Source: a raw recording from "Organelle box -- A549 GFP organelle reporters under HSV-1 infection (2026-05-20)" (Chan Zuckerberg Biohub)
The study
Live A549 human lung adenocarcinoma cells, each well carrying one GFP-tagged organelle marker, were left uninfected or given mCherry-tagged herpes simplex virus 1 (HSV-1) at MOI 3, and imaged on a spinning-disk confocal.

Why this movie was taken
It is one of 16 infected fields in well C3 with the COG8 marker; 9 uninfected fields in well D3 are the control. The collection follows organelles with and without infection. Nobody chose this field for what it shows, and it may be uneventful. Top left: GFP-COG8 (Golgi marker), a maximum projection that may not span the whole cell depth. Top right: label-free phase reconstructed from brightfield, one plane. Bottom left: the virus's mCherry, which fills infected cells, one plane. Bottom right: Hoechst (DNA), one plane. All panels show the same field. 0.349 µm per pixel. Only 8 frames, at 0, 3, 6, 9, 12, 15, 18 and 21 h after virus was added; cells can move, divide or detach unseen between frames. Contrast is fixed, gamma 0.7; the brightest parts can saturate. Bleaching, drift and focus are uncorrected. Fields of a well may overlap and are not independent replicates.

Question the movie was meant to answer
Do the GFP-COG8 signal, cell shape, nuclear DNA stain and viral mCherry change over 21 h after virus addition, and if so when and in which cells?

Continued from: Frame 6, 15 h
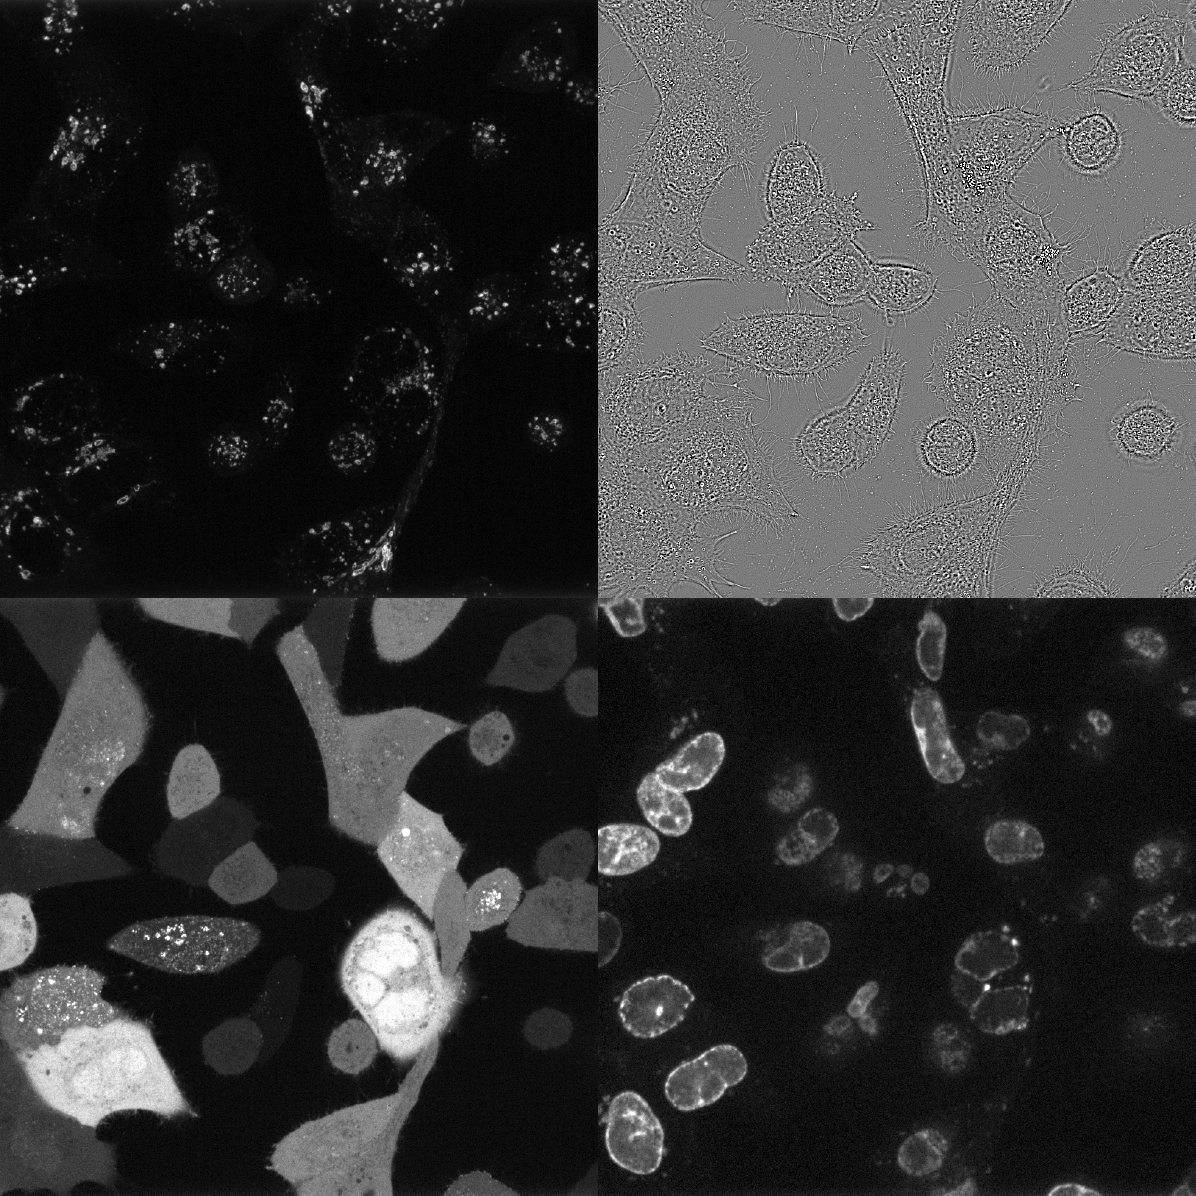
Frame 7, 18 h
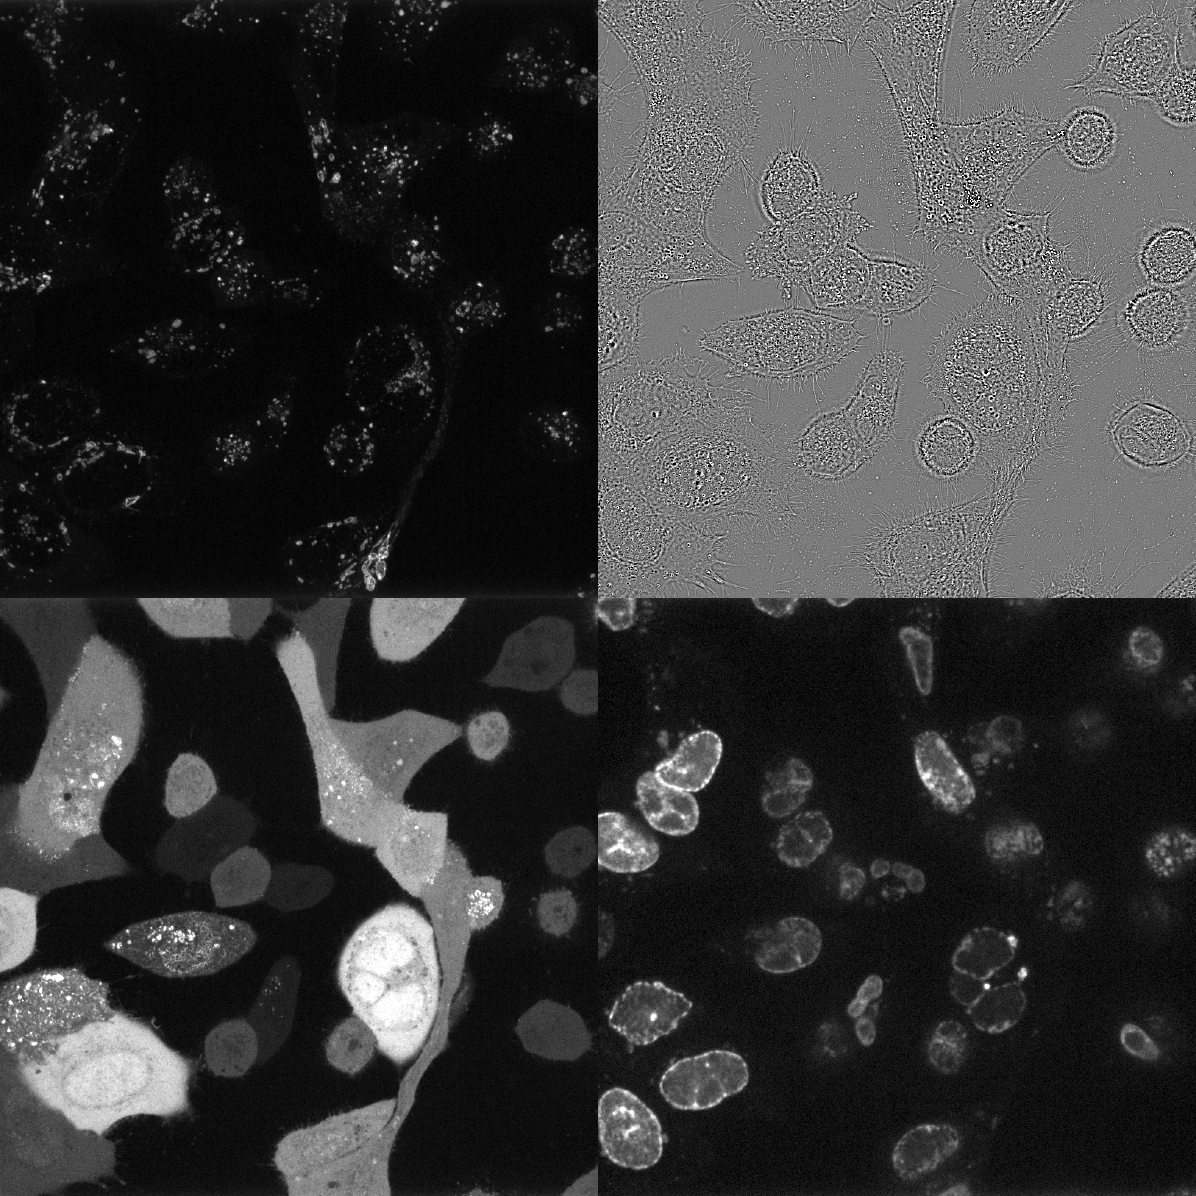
Infection is still progressing at each cell's own pace, without wholesale detachment. The bright lower-left cell, which kept elongated Golgi clumps at 15 h, now has COG8 fragments curving around its nucleus, as the large central-right cell did earlier. Golgi dispersal was thus delayed rather than prevented, while the cell at the bottom centre still keeps a dense COG8 patch despite clear mCherry.

The upper-centre spindle cell has brightened and gained puncta, and its border with the now dimmer triangular neighbour is visible again. The two therefore keep separate cytoplasm, and their 15 h match was similar expression rather than fusion. The spindle cell's new match with the cell below needs the same caution. Its nucleus has changed too: the rim and partitions seen at 15 h give way to coarse granules across the interior. Marginal chromatin may be breaking up, or the plane may now graze the nuclear surface.

mCherry puncta enlarge and multiply in the upper-left cell, more than double in number in the first expresser, and brighten in a dim central cell, which fits continued sequestration or lysosomal capture, not just high expression.

Shape changes run both ways: a spread cell at the right edge has rounded, while the lower-right round cell broadens and its nucleus becomes visible, probably by settling into the imaging plane.

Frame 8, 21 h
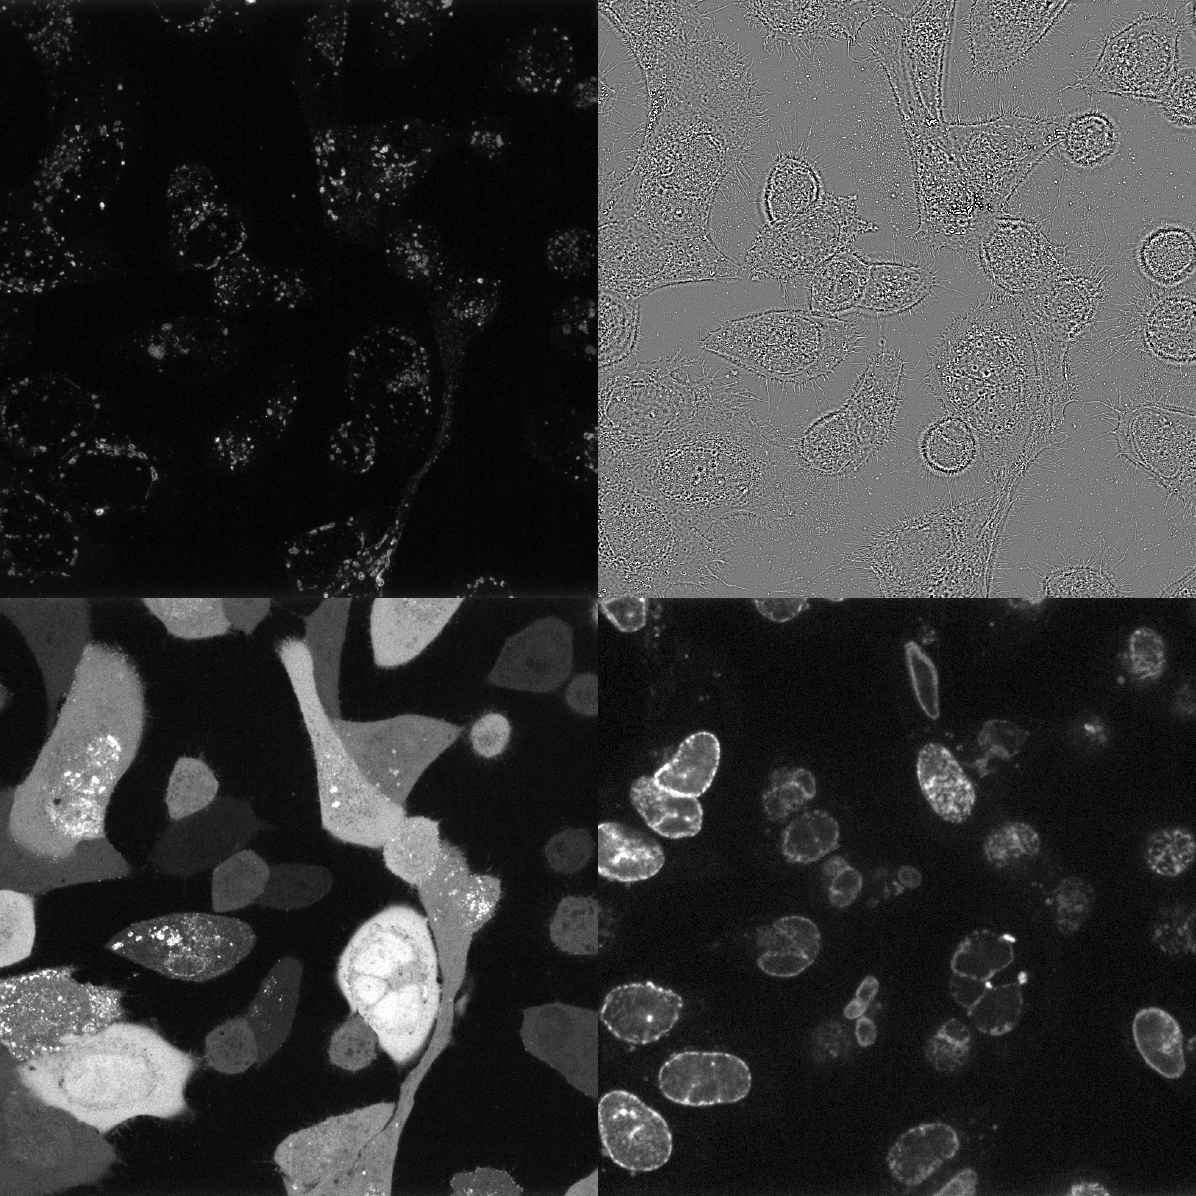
Infection has reached a late stage in which Golgi dispersal is catching up in the holdouts, while most cells stay attached. The bottom-centre cell's dense COG8 patch has loosened into separate ring-like and punctate fragments, and the upper-left cell's clumps have scattered. Nuclear remodelling continues too: the narrow nucleus at the top of the field and one upper-left nucleus are now more clearly hollow with a DNA rim, consistent with replication compartments displacing chromatin. The two early lower-left nuclei, hollow since 6–9 h, have now grown to roughly 1.5 times or more their 3 h area.

The spindle cell and the cell below it, similar in mCherry at 18 h, are separated by a clear border as the lower one rounds, so they probably had not fused. The small puncta-rich cell and the long strand-like cell beside it are still a possible fusion pair, because bright puncta now lie in both. Their diffuse levels have matched since 15 h, however, and phase still outlines the small cell, so overlap or separate puncta formation is as likely.

The spindle cell's brightest puncta become fewer although its total number hardly changes, so sequestration remains dynamic. The lower-right cell, previously round, has spread and enlarged: rounding here is reversible even with viral expression.

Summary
HSV-1 uses the host nucleus to copy its DNA and, in other work, host membranes for final envelopment. At 0 h these A549 cells lack mCherry, and most have compact juxtanuclear COG8, the sign of an organised Golgi. By 3 h one lower-left cell is already faintly positive and its nucleus shows larger chromatin-poor areas. By 6 h its nucleus is hollowed to a DNA rim and strands while its Golgi stays beside it, and the sheet has contracted into separate cells. At 9–12 h mCherry appears in most cells, COG8 breaks into puncta or ring-like bodies, and more nuclei become rimmed or partitioned, probably because replication compartments displace chromatin; the earliest nuclei also swell and their rims become beaded. By 15 h nearly every cell expresses the reporter, at very different levels. From 15 to 21 h, Golgi holdouts also disperse, and in several cells fragments surround the nucleus. mCherry puncta grow, multiply or fade while some cells round and others respread. Most cells remain attached, so the movie shows advanced remodelling without wholesale loss, but it does not show virus production.

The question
All four features change. mCherry is detectable at 3 h in one lower-left cell, in about ten cells at 6 h, in most by 9–12 h and nearly all by 15 h. Nuclear cavities are clear at 6 h in the first expresser, its neighbour and the large central-right cell, then become common by 12–21 h. COG8 fragmentation starts in rounded, faintly positive cells at 6 h, is widespread at 9–12 h and nearly general at 21 h. Total COG8 signal falls to about half by 6 h, and similarly in two other infected fields. Bare substrate rises from about 2% at 3 h to a quarter of the field at 9 h; shape then varies by cell. In two uninfected fields mCherry stays at background, gaps close, cells divide, the sheet stays confluent, most Golgi stay compact and COG8 signal holds. The changes therefore go with virus exposure rather than imaging alone, though wells were compared without inactivated virus. Three-hour gaps blur the order of events, and focus and depth limit readings of dimmer COG8 and faint or mottled nuclei.

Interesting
1. mCherry puncta are dynamic and do not follow diffuse brightness: the first expresser and a dim spindle cell have many, while its much brighter neighbour has few. Lysosomal capture is plausible, since mCherry tolerates acid; aggregates or viral assemblies are alternatives. Confidence is high for the pattern, low for the mechanism. LAMP1 labelling, bafilomycin and a capsid marker would separate these.

2. Several strong expressers hollow their nuclei before their Golgi disperses, and COG8 fragments later ring the nucleus (central-right at 15 h, lower-left by 18–21 h). The two lower-left nuclei grow to roughly 1.5 times or more their early area. Microtubules may reorganise around the nuclear envelope, or swollen nuclei may displace fragments. Confidence is moderate for the order, low for the cause. ICP8 and tubulin imaging, nocodazole and a viral DNA polymerase inhibitor would test this.

3. Contraction precedes visible mCherry in many cells and can reverse: the lower-right cell rounds before it is clearly positive, then respreads while expressing. Uninfected fields do not contract, so general handling stress is unlikely; early infection, signalling from neighbours or the inoculum itself remain. Confidence in the link to virus exposure and in reversal is moderate. UV-inactivated virus, imaged every few minutes, would distinguish them.

